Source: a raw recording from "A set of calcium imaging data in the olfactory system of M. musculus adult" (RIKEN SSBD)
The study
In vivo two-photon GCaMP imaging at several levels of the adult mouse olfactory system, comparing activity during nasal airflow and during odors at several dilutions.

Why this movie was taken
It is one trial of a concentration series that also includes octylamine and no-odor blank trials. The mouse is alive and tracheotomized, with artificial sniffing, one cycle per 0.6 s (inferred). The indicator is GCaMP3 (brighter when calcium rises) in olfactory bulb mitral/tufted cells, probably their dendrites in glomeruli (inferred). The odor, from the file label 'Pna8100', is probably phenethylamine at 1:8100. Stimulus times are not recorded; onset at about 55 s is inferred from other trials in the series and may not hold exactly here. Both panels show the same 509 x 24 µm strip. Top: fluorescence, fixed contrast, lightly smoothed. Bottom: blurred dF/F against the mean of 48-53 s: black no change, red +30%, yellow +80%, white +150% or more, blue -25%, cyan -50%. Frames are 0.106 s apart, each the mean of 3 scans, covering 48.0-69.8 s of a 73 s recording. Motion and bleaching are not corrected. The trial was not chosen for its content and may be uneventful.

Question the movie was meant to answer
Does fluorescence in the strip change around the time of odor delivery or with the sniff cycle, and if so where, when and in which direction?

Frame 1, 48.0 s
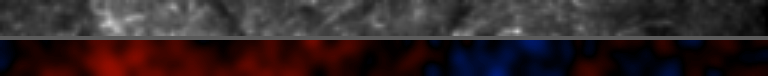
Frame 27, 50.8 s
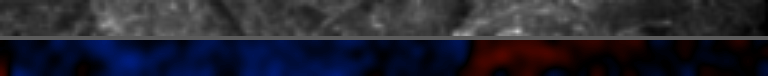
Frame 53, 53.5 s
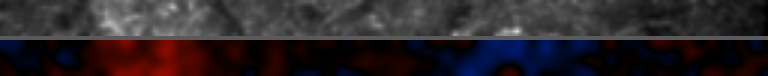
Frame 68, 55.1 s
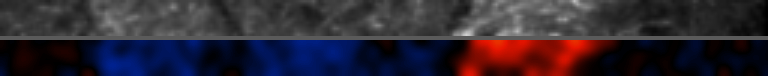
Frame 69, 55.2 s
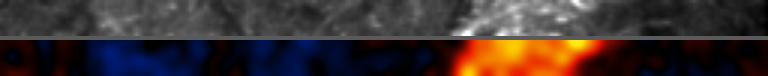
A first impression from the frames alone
Late excitation scales across territories like airflow sensitivity, hinting at a mechanosensory or flow-switch response. Seen: before odor the cluster and broad stretch swing by about 10% and 5% with the sniff; in the late event they reach about 43% and 21%, nearly the same 2:1 ratio. They then decay together over about three seconds while the rhythm continues. Established: sensory neurons can respond to airflow pressure. Inference: the late event may be a strong version of the airflow drive, for example a pressure or flow transient when the odor valve closes, rather than an odor-off response. The far tissue, with little clear rhythm, also rises, which counts against this. The matching ratio rests on two territories only.

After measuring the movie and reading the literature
Burst at odor end: odor-off or airflow unresolved
When a weak odor ends, several smell-processing territories in a mouse's brain light up for a few seconds; this was absent at the same moment in the one no-odor trial, which favors an after-odor response, but the first second scales with each territory's airflow sensitivity, so a contribution from airflow switching cannot be ruled out.

The decisive tests, nasal flow or pressure at valve switching and flow steps without odor, cannot be run on these files. What follows is one mouse, one strip, one trial per condition.

Before odor, two territories, a bright cluster and a broad stretch, pulse with the 0.6 s sniff. Six seconds after the odor glomerulus switches on, both brighten with far tissue. This is real: the first cycle averages +46% and +23%, and two-cycle steps are 4.5 and 2.8 times the largest pre-odor fluctuation. Motion and saturation do not explain it. Averaging and smoothing cannot make it, though uncorrected offset can inflate bin correlations.

The stated 2:1 airflow ratio is wrong: amplitudes are 11.8% and 8.3%, ratio 1.37. Yet measured from the last odor cycles, the first two event cycles have ratio 1.41, and the octylamine 1:8100 trial gives 0.99 against its own airflow ratio of 1.09. So early scaling holds in 2 of 2 low-dose trials. Against a pre-odor baseline it does not (1.79, 0.76), and by cycles 3-4 it is lost in both (0.50, 0.60). The two territories do not decay in step.

For an odor-offset response: the event follows odor-on by about 6.0 s in 4 of 4 odor trials; cluster and broad stretch show nothing at 61 s in the 1 blank; both were suppressed at odor onset in 2 of 2 low-dose trials; and with octylamine the broad stretch keeps rising for four cycles. 

Against it: the early airflow match is better than any match to suppression, whose ratio is 2.69 and 1.87, and suppression predicts nothing by bins once sniff amplitude is known (partial r 0.06). Also, the blank has a one-cycle rise at 55.0 s in all five regions measured, with a cluster-to-stretch ratio of 1.37 and a profile resembling the late event (r 0.69, 95th percentile elsewhere 0.50). Some switch-related or residual-odor transient therefore reaches this tissue, and may add to the first cycle. The two high-dose octylamine trials are uninformative here because odor itself excites both territories.

We judge odor offset most likely as the main cause (about 60%), flow transient about 20%, washout odor about 18%. Release from suppression is an inference, not a finding. Offset calcium rises are known in juxtaglomerular cells (PMC3578271), and mitral/tufted cells signal concentration decrements (PMC6397952). The probable source, Iwata et al. 2017, could not be read. What would be new is only the early scaling with airflow, seen in two trials; repeated blanks with flow traces would settle it.

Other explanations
1. Flow or valve transient acting on airflow-sensitive input (the reader's reading): about 20% as main cause, about 40% as contributor to the first cycle. For: points (a) and (b) above; abrupt first-cycle peak. Against: absent from C and B at 61 s in 1 of 1 blank; no rise in C or B at odor-on in 2 of 2 low-dose trials (though odor suppression could mask it); far tissue with 2% sniff amplitude rises 25 points; ratio drifts from airflow after two cycles; in the main event C half-rises 0.20 s before the predicted rhythm peak against 0.139 ± 0.011 s, and B trails C by 0.04 s against -0.003 ± 0.023 s (one event). Blank and odor lines may differ in flow, and the blank is a single trial.

2. Lingering or falling odor at washout driving less sensitive territories: about 18%. For: L stays raised after 61 s; at higher octylamine C and B are excited. Against: in the Pna trial they were suppressed or near baseline during odor. Needs a concentration trace.

3. Motion, bleaching or display artefact: about 2%. Image shift before and during the event differs by at most 0.15 decoded px; neighboring regions change in opposite directions in the same frames.

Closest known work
Nearest opened: PMC3578271 (passages): some juxtaglomerular neurons show a calcium rise at odor offset, with latency following stimulus duration. Same: offset-locked calcium rise in mouse bulb in vivo. Differs: single juxtaglomerular cells, not probable mitral/tufted neuropil; no airflow scaling in the passages read. Left as new: only the early match to airflow ratio, in 2 low-dose trials.

PMC6397952 (passages): a subset of mitral/tufted cells signals concentration decrements; flows and impedances were equalised to minimise valve pressure transients. Same: decrement response and the valve concern. Differs: concentration steps, spikes.

PMC8059884 (passages): mitral/tufted calcium suppression is nearly always accompanied by suppressed glutamate input. Bears on mechanism; no such offset event in the passages read.

PMC11908152 (passages): suppression and concentration-dependent sign changes in mitral/tufted glomeruli. Differs: not offset or airflow.

PMC13116878 (opened in part): reviews airflow responses in about half of sensory glomeruli and 80% of mitral glomeruli, citing Iwata 2017. Differs: no offset event in the parts read.

PMC5719977 (word search only): no match for offset or rebound.

PMC3027679 and PMC7335155 not opened.

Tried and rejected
Motion, saturation, drift: rejected as causes. Comparing the octylamine ratio with the main trial's airflow ratio: rejected as unfair, since that trial's own airflow ratio is 1.09; against it the first two cycles match. High-dose octylamine as a refutation: rejected, because B's fall is the end of a strong odor response. Shared gain as the whole explanation: supported by bins (onset suppression r -0.96 with sniff amplitude) but not between territories (suppression C:B 2.69 and 1.87). Sniff lock versus clock lock: confounded, as 6.0 s is ten sniffs. Additive versus multiplicative: undecided; first-cycle swing is enlarged, C then returns near normal, B stays modestly raised.

Processing: frames average 3 scans, are smoothed, and the display gamma was inverted by us from a compressed movie; detector offset is not subtracted. None can create a timed event that differs in sign between regions, but offset and out-of-focus light can scale all dF/F in a bin together and so inflate the bin correlation. The 24 µm strip shows only parts of glomeruli.

